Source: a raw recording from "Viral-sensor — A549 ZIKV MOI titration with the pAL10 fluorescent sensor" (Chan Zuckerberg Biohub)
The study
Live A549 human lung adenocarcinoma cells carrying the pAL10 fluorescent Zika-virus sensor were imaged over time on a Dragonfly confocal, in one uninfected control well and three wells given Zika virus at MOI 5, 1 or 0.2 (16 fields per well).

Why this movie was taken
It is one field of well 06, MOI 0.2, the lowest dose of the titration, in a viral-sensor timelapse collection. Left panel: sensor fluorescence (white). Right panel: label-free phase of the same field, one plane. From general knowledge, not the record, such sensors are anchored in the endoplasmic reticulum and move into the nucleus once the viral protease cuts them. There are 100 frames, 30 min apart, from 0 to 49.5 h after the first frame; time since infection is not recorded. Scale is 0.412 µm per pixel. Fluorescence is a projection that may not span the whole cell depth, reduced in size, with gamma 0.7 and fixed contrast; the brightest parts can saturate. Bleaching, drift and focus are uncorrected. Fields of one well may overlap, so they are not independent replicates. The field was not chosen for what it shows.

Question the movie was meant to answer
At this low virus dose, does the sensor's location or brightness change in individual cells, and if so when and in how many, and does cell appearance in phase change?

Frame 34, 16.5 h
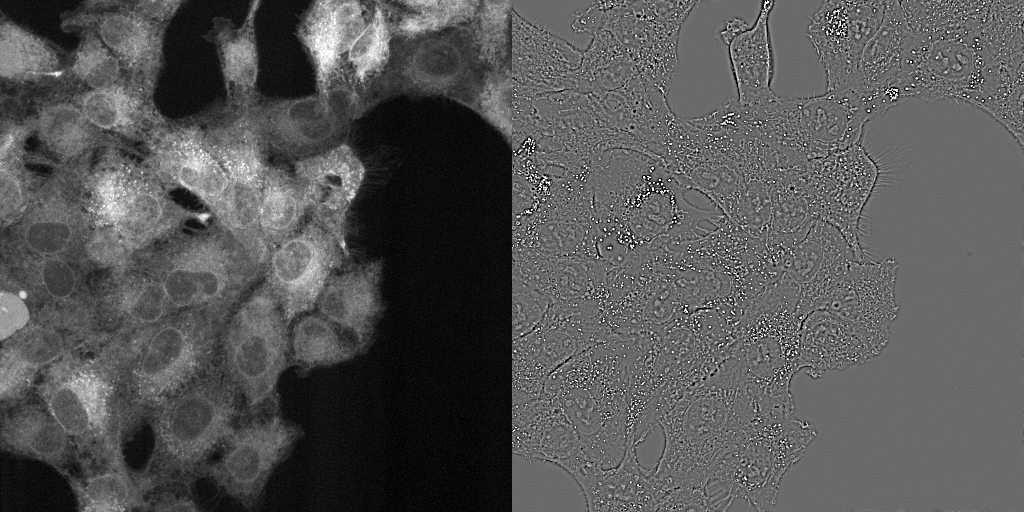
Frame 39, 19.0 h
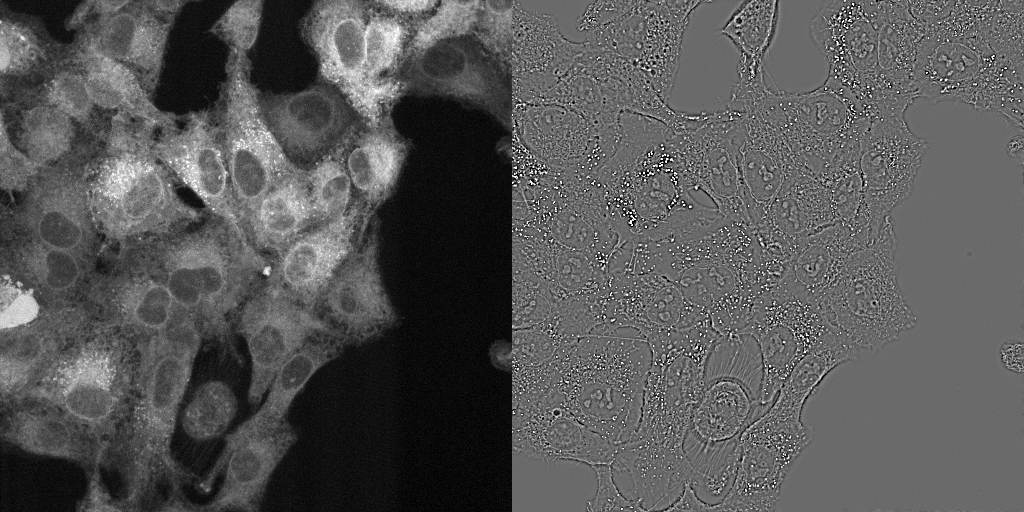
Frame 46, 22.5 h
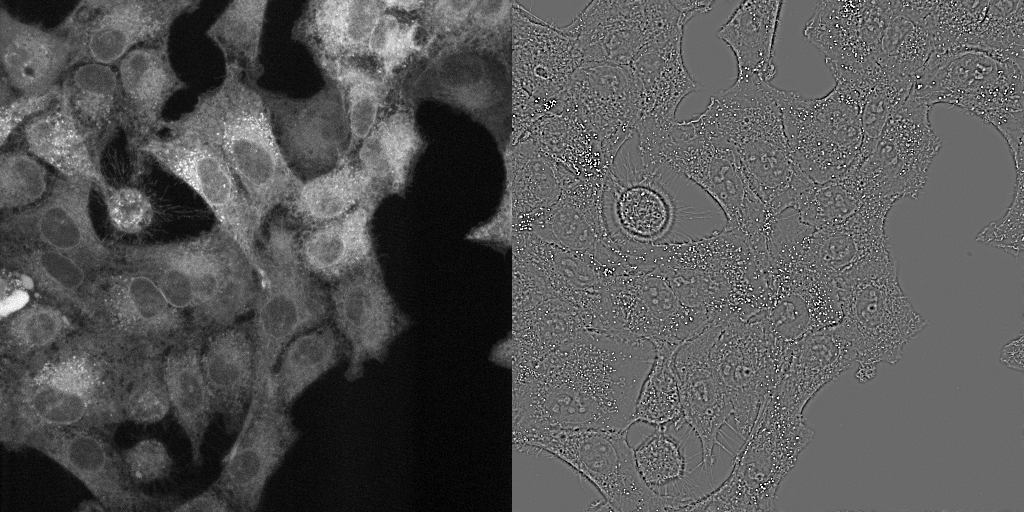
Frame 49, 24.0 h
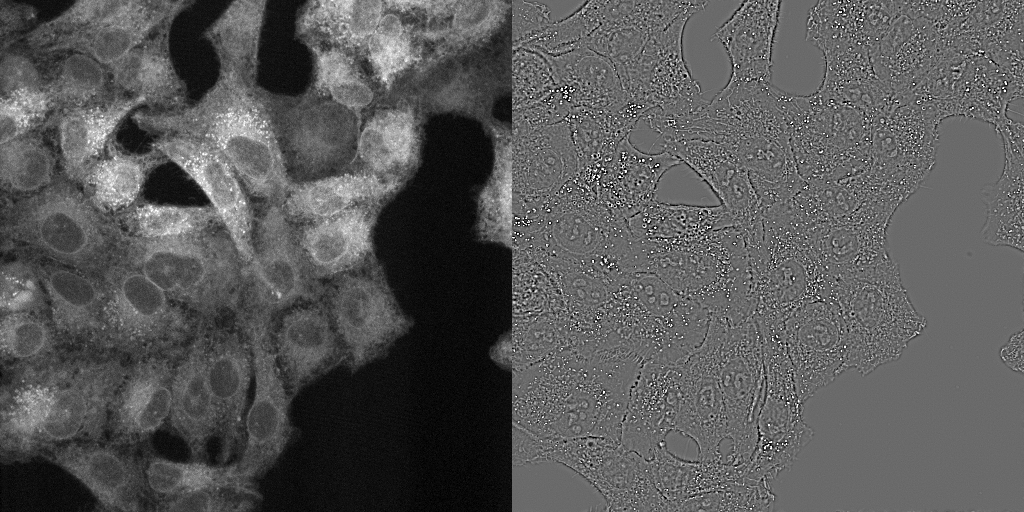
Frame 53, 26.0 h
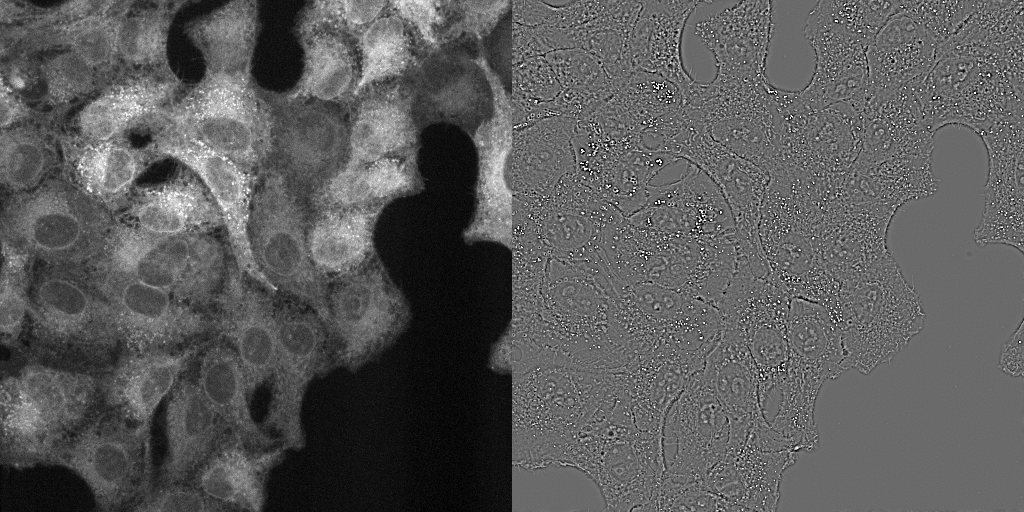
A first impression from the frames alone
The second wave of conversion appears beside the place where an earlier converted cell was lost. The left-edge cell fills its nucleus from about 15 h and abruptly loses its sensor at 24 h. The left-side cell that converts at about 31 h lies close to that site, while the other 30 or more cells in view stay unconverted. A gap of about 15-16 h between the two onsets could fit one Zika cycle, with virus released before or at death infecting a touching neighbour. The notes treat the onsets as scattered and do not consider this proximity. Chance, slow primary infection, and stage or cell movement are alternatives, and a single pair cannot establish spread.

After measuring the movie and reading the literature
Cells near early Zika-infected cells light up later
In a few fields of lung cells given little Zika virus, five of six later-infected cells that could be traced had been near an earlier infected cell, which suggests but does not prove local spread, and in the pair examined closely the later cell responded too soon after its neighbour vanished for that loss to be the likely source.

What would prove spread is missing: no entry block, no virus label, one well, and only two of the five other movies could be tested. In this movie alone the proximity test is negative (p 0.48).

The sensor enters the nucleus once the viral protease frees it, so an evenly filled nucleus marks infection. The reader's pair is real. The early cell fills at about f31 and loses its signal between f48 and f49. The later cell is traced to its birth at f22-24, sits beside the early cell throughout f27-48, and converts at f58-61. Back-tracking could have refuted this and did not. The other late cell here, R, traces to a place 375 px from any early converter.

Field 001002 is where the pattern gains weight. Four late converters trace to 58-90 px from an early converter or its daughters; one is traced as its mother. In the two fields with both kinds of cell, 5 of 6 late converters lie within 40 µm, against 16 of 60 marked nuclei (p 0.006, cut-off chosen afterwards); with a 30 µm cut-off it is 3 of 6 (p 0.053). The rank test gives p 0.022. My earlier p 0.0015 used only cells already thought near. Nuclei were marked by eye. Two of five early converters, T and the 001001 cell, have no later-converted neighbour.

Hand-read onsets fall at f28-31 (5 cells) and f60-84 (9 cells). A bright nucleus first visible at f53 near T's place may be T again, or a new case inside the gap; counting it weakens the gap from p 0.002 to 0.02.

The title stresses the place where the donor was lost. Timing argues against release at that loss: L converts only 4.5-6 h later, while a similar A549 sensor first responds at 9.5 h at MOI 10 (PMC5850402). So, by inference, infection came earlier, while the neighbour was still present. Whether sensor loss is death is not shown; the projection could miss a lifting cell. Contact, short-range free virus, patchy inoculum and donors outside the frame stay open.

Committed reading: local second-round infection from early-converted cells, about 0.5; slow primary infection with chance proximity is the chief rival, about 0.3. The record reports none of this. Local spread of flaviviruses is known in kind (PMC10723532 and PMC4488468, abstracts). Left as new is only the single-cell timing and position of a few late conversions. Blinded tracking of all 16 fields, counting overlaps once, with an entry blocker added after 15 h, would decide.

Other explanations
1. Slow primary infection plus chance proximity (about 0.3). For: six testable events, one field carries the statistic, R is far from every seen early cell, p 0.48 in this movie. Against: the empty interval; L's sister did not clearly convert, which weakly argues against infection before the f22-24 division (inference).
2. Patchy inoculum or locally more permissive cells (about 0.1). For: gives clustering, and could make neighbours late. Against: gives no clear two-wave timing.
3. Release at donor loss (about 0.05). For: same place. Against: 4.5-6 h for L. For P and Q the two candidate losses precede onset by about 7 and 3.5 h. MOI 5 latency in this sensor was not measured, so this rests on PMC5850402 and on first conversions at about 13.5-15 h here.
4. Unseen donors outside the frame: not excluded, as E and L are at the border; local spread without E as source.
5. Artefact (under 0.05). Each frame is a separate time point and no averaging is stated. The projection may miss depth, so E's one-frame drop could partly be lifting out of the imaged range; saturation hides E's true peak. Gamma and size reduction cannot create L's filled nucleus, which persists with a cleared cytoplasm to f100, or alter back-tracked positions.

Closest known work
Nearest opened: PMC5850402 (passages). Same: A549, Zika, protease-cleaved reporter with nuclear GFP, live imaging of onset and death, infected versus neighbouring uninfected cells. Different: MOI 10; first nuclear signal 9.5 hpi; passages read do not test where later conversions arise. Left as new here: only single-cell timing and position of late conversions at low MOI, in a few cells.
PMC9640912 (opened, passages): FlavER, ER-anchored reporter, dengue in U2OS, translocation from about 8 h; 20 h movie; no spread analysis in passages read.
PMC10723532 (abstract only): Zika-induced nanotubes carry viral material to neighbouring uninfected cells; no protease sensor, no second-wave timing.
PMC4488468 (abstract only): dengue cell-to-cell spread and foci in mosquito cells.

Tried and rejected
Smoothness-based detection of filled nuclei was swamped by bright unconverted cells; a multi-threshold version returned nothing, probably timed out. Automatic marking of unconverted nuclei hit cytoplasmic gaps, so nuclei were listed by eye from one frame (f46), unblinded. The first permutation used four cells already thought near, p 0.0015; placing the two others at worst ranks gave 0.21. Both were then back-tracked and all six used, p 0.022. The a check gap test used f23 for the 001001 onset; images showed it later, so it was rerun. The bright-object counter also fired in 001000 (2, 2 and 1 objects at f50, f55, f70) and the control (f5, f35); none is a conversion by eye in the sheets seen, so the counter is not used as evidence. Identity of A in 001002 across f50-51, where it changes shape and jumps about 50 px, is likely but not certain. Release at donor loss was considered and judged unlikely on timing.

